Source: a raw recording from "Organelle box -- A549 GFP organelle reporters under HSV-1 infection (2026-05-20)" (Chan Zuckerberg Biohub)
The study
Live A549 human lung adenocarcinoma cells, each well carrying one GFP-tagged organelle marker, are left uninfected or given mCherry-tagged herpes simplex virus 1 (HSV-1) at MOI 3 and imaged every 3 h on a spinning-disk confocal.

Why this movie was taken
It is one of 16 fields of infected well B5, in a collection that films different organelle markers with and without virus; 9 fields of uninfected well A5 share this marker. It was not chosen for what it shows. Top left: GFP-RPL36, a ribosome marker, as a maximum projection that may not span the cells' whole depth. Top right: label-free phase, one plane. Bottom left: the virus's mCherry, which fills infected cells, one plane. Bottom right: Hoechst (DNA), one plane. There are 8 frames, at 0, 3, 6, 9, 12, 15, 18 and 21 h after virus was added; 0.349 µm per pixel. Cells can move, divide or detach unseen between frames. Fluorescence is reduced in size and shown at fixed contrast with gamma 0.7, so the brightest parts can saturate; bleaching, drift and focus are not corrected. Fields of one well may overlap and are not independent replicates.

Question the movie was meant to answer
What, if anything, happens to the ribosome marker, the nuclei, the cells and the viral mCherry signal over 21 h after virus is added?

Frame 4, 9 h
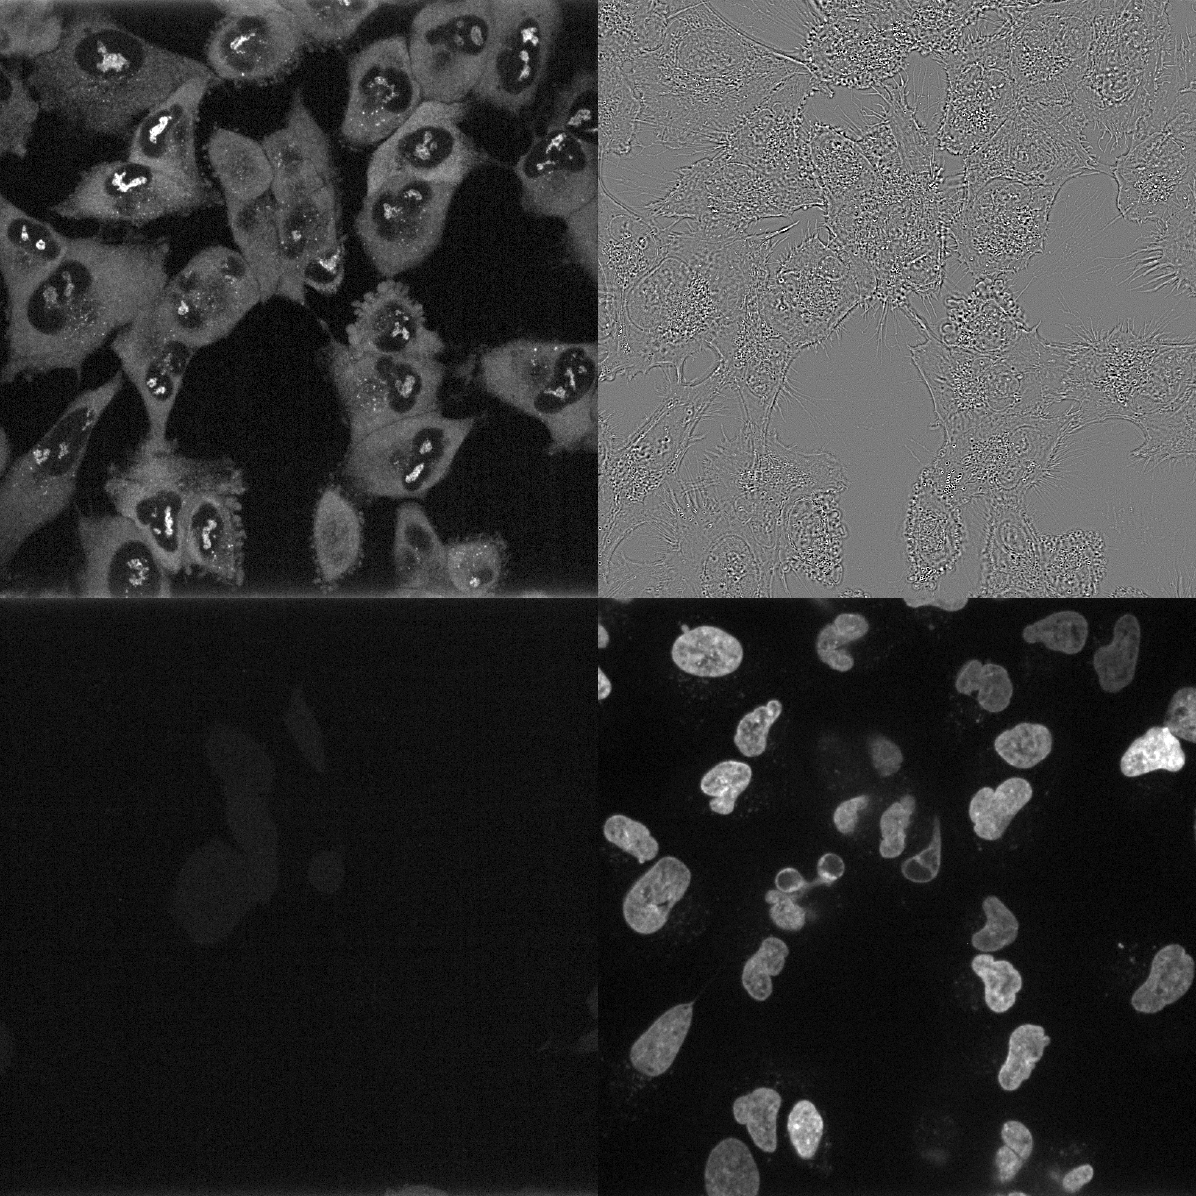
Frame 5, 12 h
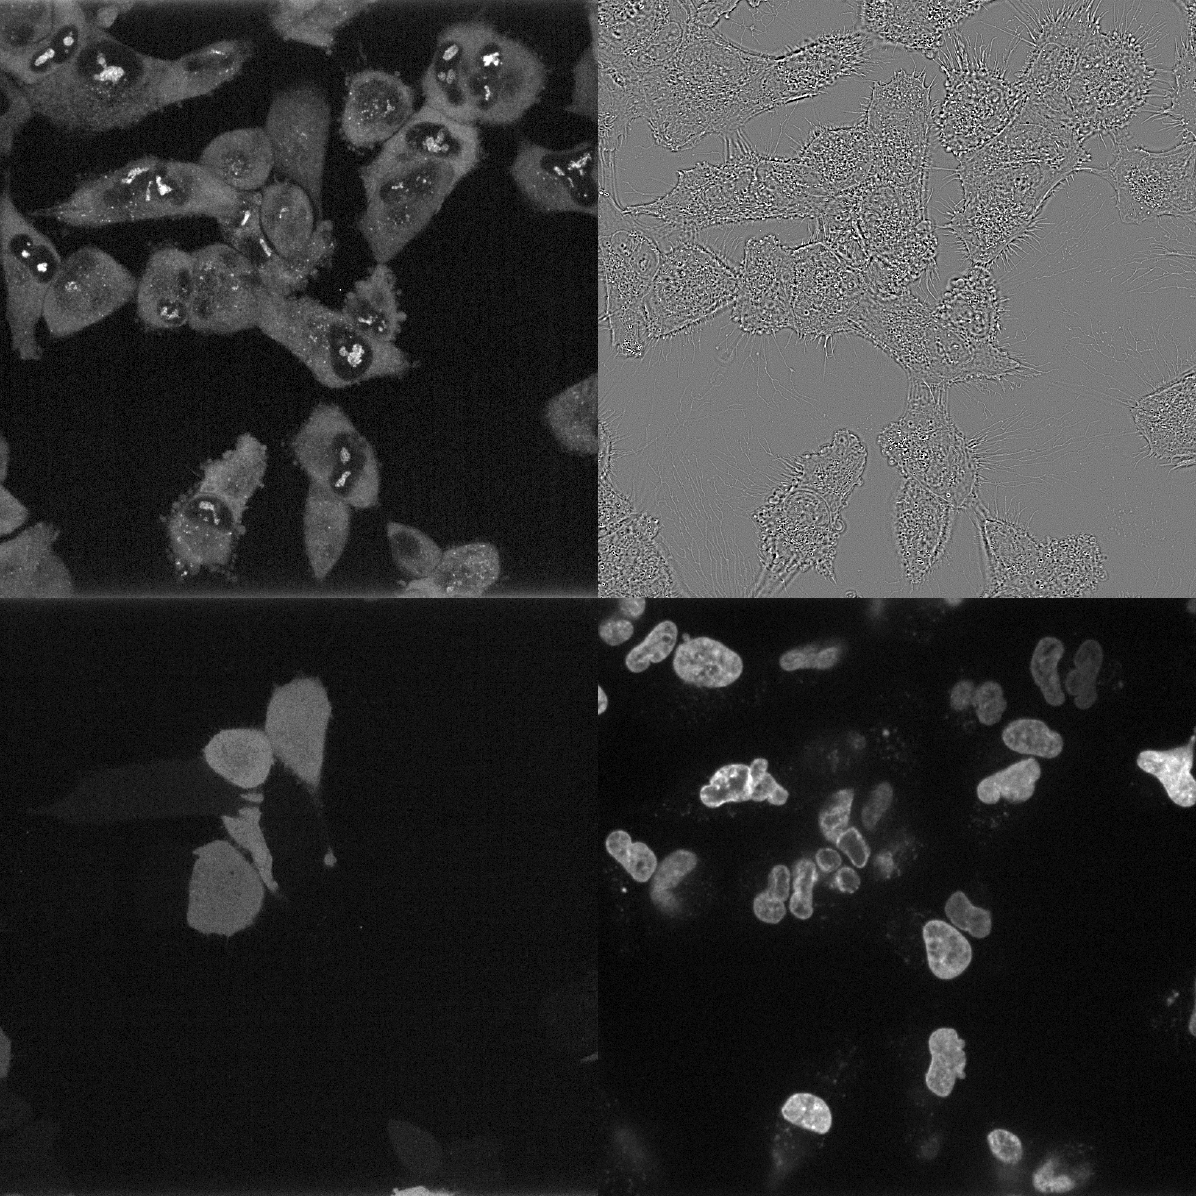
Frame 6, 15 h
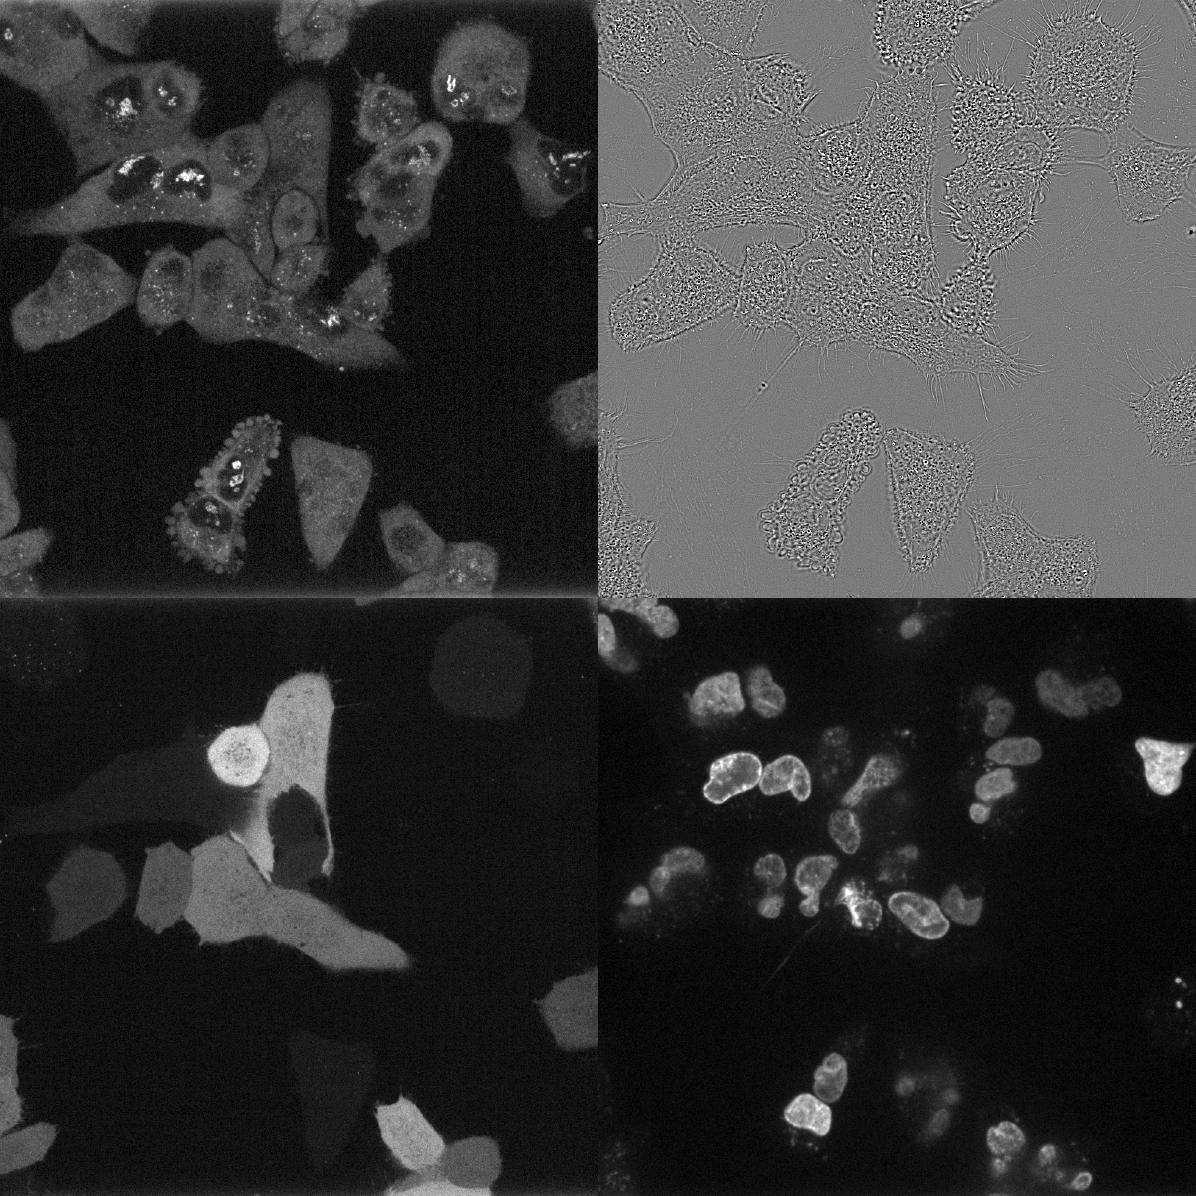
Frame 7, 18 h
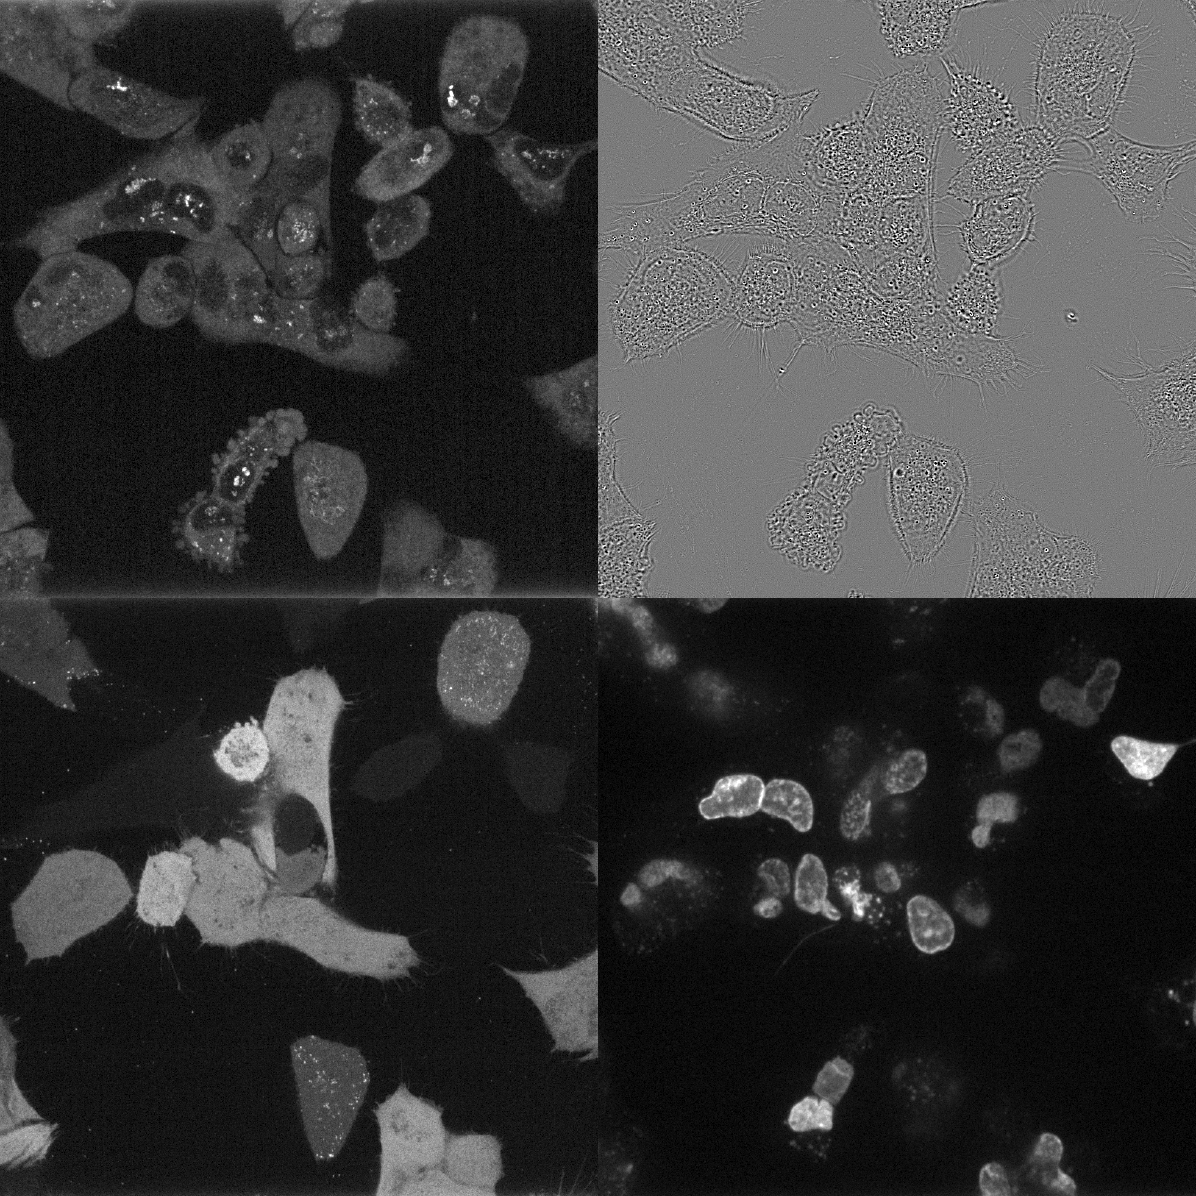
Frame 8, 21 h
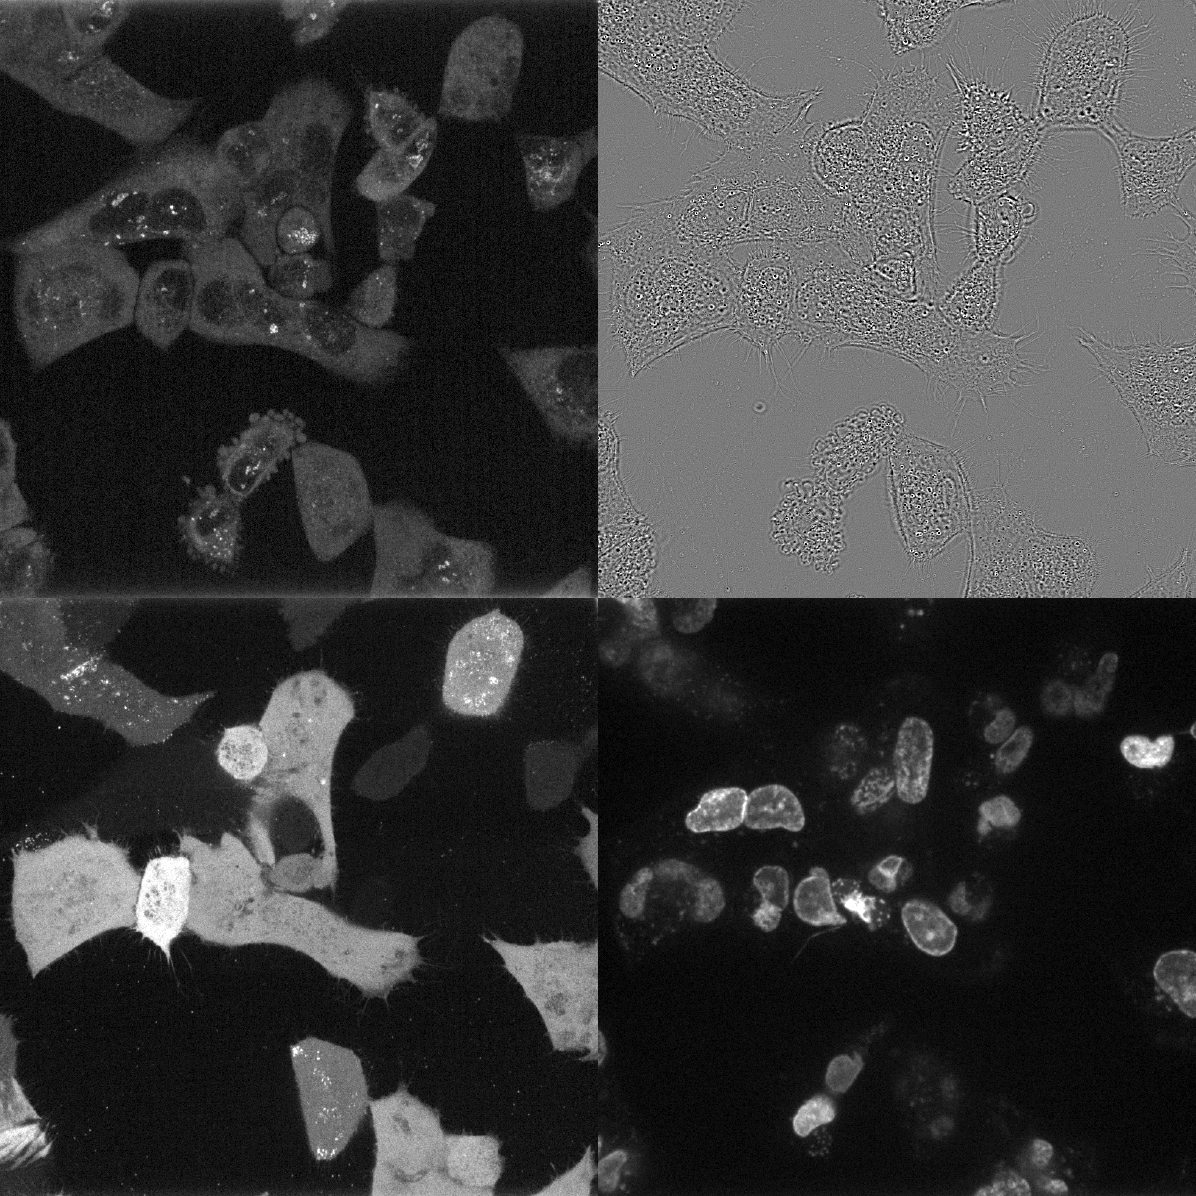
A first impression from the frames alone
Two nuclei in one evenly mCherry-positive body lose nucleolar RPL36 at different times. Seen: two cells with a seam at 9 h share one smooth outline by 15 h, with even mCherry throughout. One nucleus has no bright nucleoli by 18 h, while the other keeps them until between 18 and 21 h. Inference: if the cytoplasm is truly shared, nucleolar RPL36 loss is set by events inside each nucleus, such as genome number or replication-compartment growth, rather than by cytoplasmic viral protein dose alone. It makes a natural two-nucleus, one-cytoplasm test. Limits: fusion is unproven, the projection may miss depth, and the interval is 3 h.

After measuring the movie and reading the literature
Two nuclei, one fused cell, staggered nucleolar loss
In one body that two virus-infected lung cells appear to have formed by merging, one nucleus lost its bright ribosome-protein spots at least one 3-hour frame before the other, possibly because the two nuclei came from cells at different stages of infection.

First, what could not be tested. There is no membrane marker, no viral stage marker, no second nucleolar marker and no z-stack, so fusion and the cause of the lag are inferred. Fused bodies were not counted blind. The claim rests on 1 two-nucleus body, with mixed support from 1 three-nucleus body in 1 of 3 other infected movies, all from one well.

Seen. At 9 h a dark seam separates two cells; by 12 h one outline holds both nuclei. mCherry, undetectable at 12 h, then rises with equal medians in the two halves, 255 and 255 at 18 h, while unfused neighbours keep sharp steps. Perinuclear rings are less equal, 186 and 221. The right nucleus loses most bright RPL36 between 12 and 15 h and has none at 18 h; the left still has 94k at 18 h and almost none at 21 h. Uninfected nuclei show no such decline.

Inferred. The reader proposed that events inside each nucleus set the timing. In this body, cytoplasmic reporter level alone does not predict it. But the nuclei already differed at 9 h, so a lag carried over from two separately infected cells is the simpler account; onset of HSV-1 expression varies by more than 3 h between cells. Which cell was ahead is unknown, as neither had mCherry before merging. In field_B_5_6 one of three nuclei has little bright RPL36 at 15 h (2.9k against 33k and 105k). At 12 h its peak and chromatin-rim values do not separate it from one neighbour, although it looks different by eye.

Against. The other two nuclei of that body lose their nucleoli together, and most nuclei of a larger syncytium fade at about the same time, so asynchrony is not general. Hollow chromatin went with loss at 18 h only, not at 15 or 21 h. Across 422 nuclear measurements nucleolar signal followed mCherry (partial r -0.50) and not the rim index (0.03). The GFP mixing check by spots disagreed with the rings at 12 h. A swap of nuclear identity between 12 and 15 h is possible.

Could processing have made it? A maximum projection could hide a tilted seam or lay cytoplasmic puncta over a nucleus, and may miss depth. It is unlikely to give 306 bright pixels in one sharply outlined nucleus and none in the next in the same frame. Saturation affects peak size, not presence. Late bright bodies may be remnants or VICE-like aggregates.

Print. The record has no paper. The nearest opened work, PMC12204162, shows ribosomal proteins entering VICE domains; nucleolar dispersal is known. Left as new is only the within-body lag: a real, small case of ordinary infection asynchrony surviving apparent fusion.

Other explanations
1. Nucleus-intrinsic control arising after fusion (genome number, compartment growth, DNA content), the reader's idea: about 15%. For: lag of 3-6 h in apparently shared cytoplasm; hollow chromatin with loss at 18 h. Against: nuclei differed before merging; rim/core was no different at 15 h or 21 h; across 422 infected nuclear measurements at 9-21 h nucleolar peak did not follow rim index at matched mCherry (partial r 0.03; -0.32 at 21 h only) but did follow mCherry (rho -0.51; partial -0.50). Index is single-plane and time is confounded.
2. No true fusion, two appressed cells: about 15%. For: no membrane label; a maximum projection could hide a tilted seam; mCherry is one plane; unequal mCherry rings. Against: equal half medians, one outline in phase.
3. First nucleus's nucleoli merely outside the projected depth: about 5%. Against: its outline is crisp in GFP and Hoechst at 18 h. Not excluded without stacks.
4. Other or undetermined: about 10%.
Separately, compatible with all: bright bodies at 15-18 h may be remnants or VICE-like aggregates and not nucleoli (about 30%). The left signal rises after 12 h and ribosomal proteins enter VICE domains. Untested.
Bleaching: rejected, both nuclei share each frame; control peak stays 2.26-2.47.

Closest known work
Nearest opened: PMC12204162 (passages). HSV-1 draws preexisting and new ribosomal proteins (six examined; RPL3 in detail) into nuclear VICE domains by 8 h in fibroblasts. Same: ribosomal protein relocates in infected nuclei. Differs: no comparison of nuclei sharing a cytoplasm in the passages read. Left as new: one, perhaps two, bodies with nuclei out of step.
PMC3019417 (whole text): HSV-1 disperses nucleolin and B23 through UL24; fibrillarin, RNA Pol I and UBF move independently of UL24. Same: nucleolar dispersal. Differs: other proteins, no two-nucleus test.
PMC2885023 (passages): UBF goes to replication compartments; B23 not markedly affected until after 8-14 h, dispersed by 24 h. Same timing range.
PMC5671993 (passages): onset of HSV-1 gene expression varies by more than 3 h between cells, enough to explain this lag.
PMC5962101 (abstract): HSV-1 cell fusion. PMC10535440 (abstract): UL24 and syncytial plaques. PMC5473834 (abstract): chromatin margination.
PMC13556964 (passages), PMC12262588 (passages), PMC7948757 and PMC6546242 (word searches, no match): nothing found on nuclei out of step in one syncytium. PMC2798432 could not be opened.

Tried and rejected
Automatic watershed merged or mis-split touching nuclei at 15-21 h; replaced by hand-drawn outlines, which were not drawn blind. Census across six movies: no overall link between chromatin rim and nucleolar loss at matched mCherry. The census does detect the known effect (infected median peak 2.79 at 9 h to 1.44 at 21 h; control 2.42 to 2.31), but 11-26% of control nuclei also score as lacking a bright nucleolus (peak below 1.6), so absence in one nucleus at one time is not itself abnormal; the evidence is the fall in tracked nuclei. Nuclear mCherry enrichment in field_B_5_15 was small and inconsistent (977 and 991 against 813 in another nucleus and 869 in cytoplasm at 21 h; none at 15 h); not used. GFP left/right spot check failed at 9 h (a point fell outside the cell) and gave 307/106 at 12 h, unlike the rings, and 169/156 at 15 h; spots not verified, so GFP mixing is weak evidence. Hoechst brightness was not a constant identity tag.
Withdrawn from the first draft: that nucleus B in field_B_5_6 had measurably marginated chromatin at 12 h (rim/core 1.00); it is so by eye, and by number only at 15 h (1.55 against 0.83 and 1.26). Also withdrawn: 'suggestive' repeats in two further movies, which were not scored.

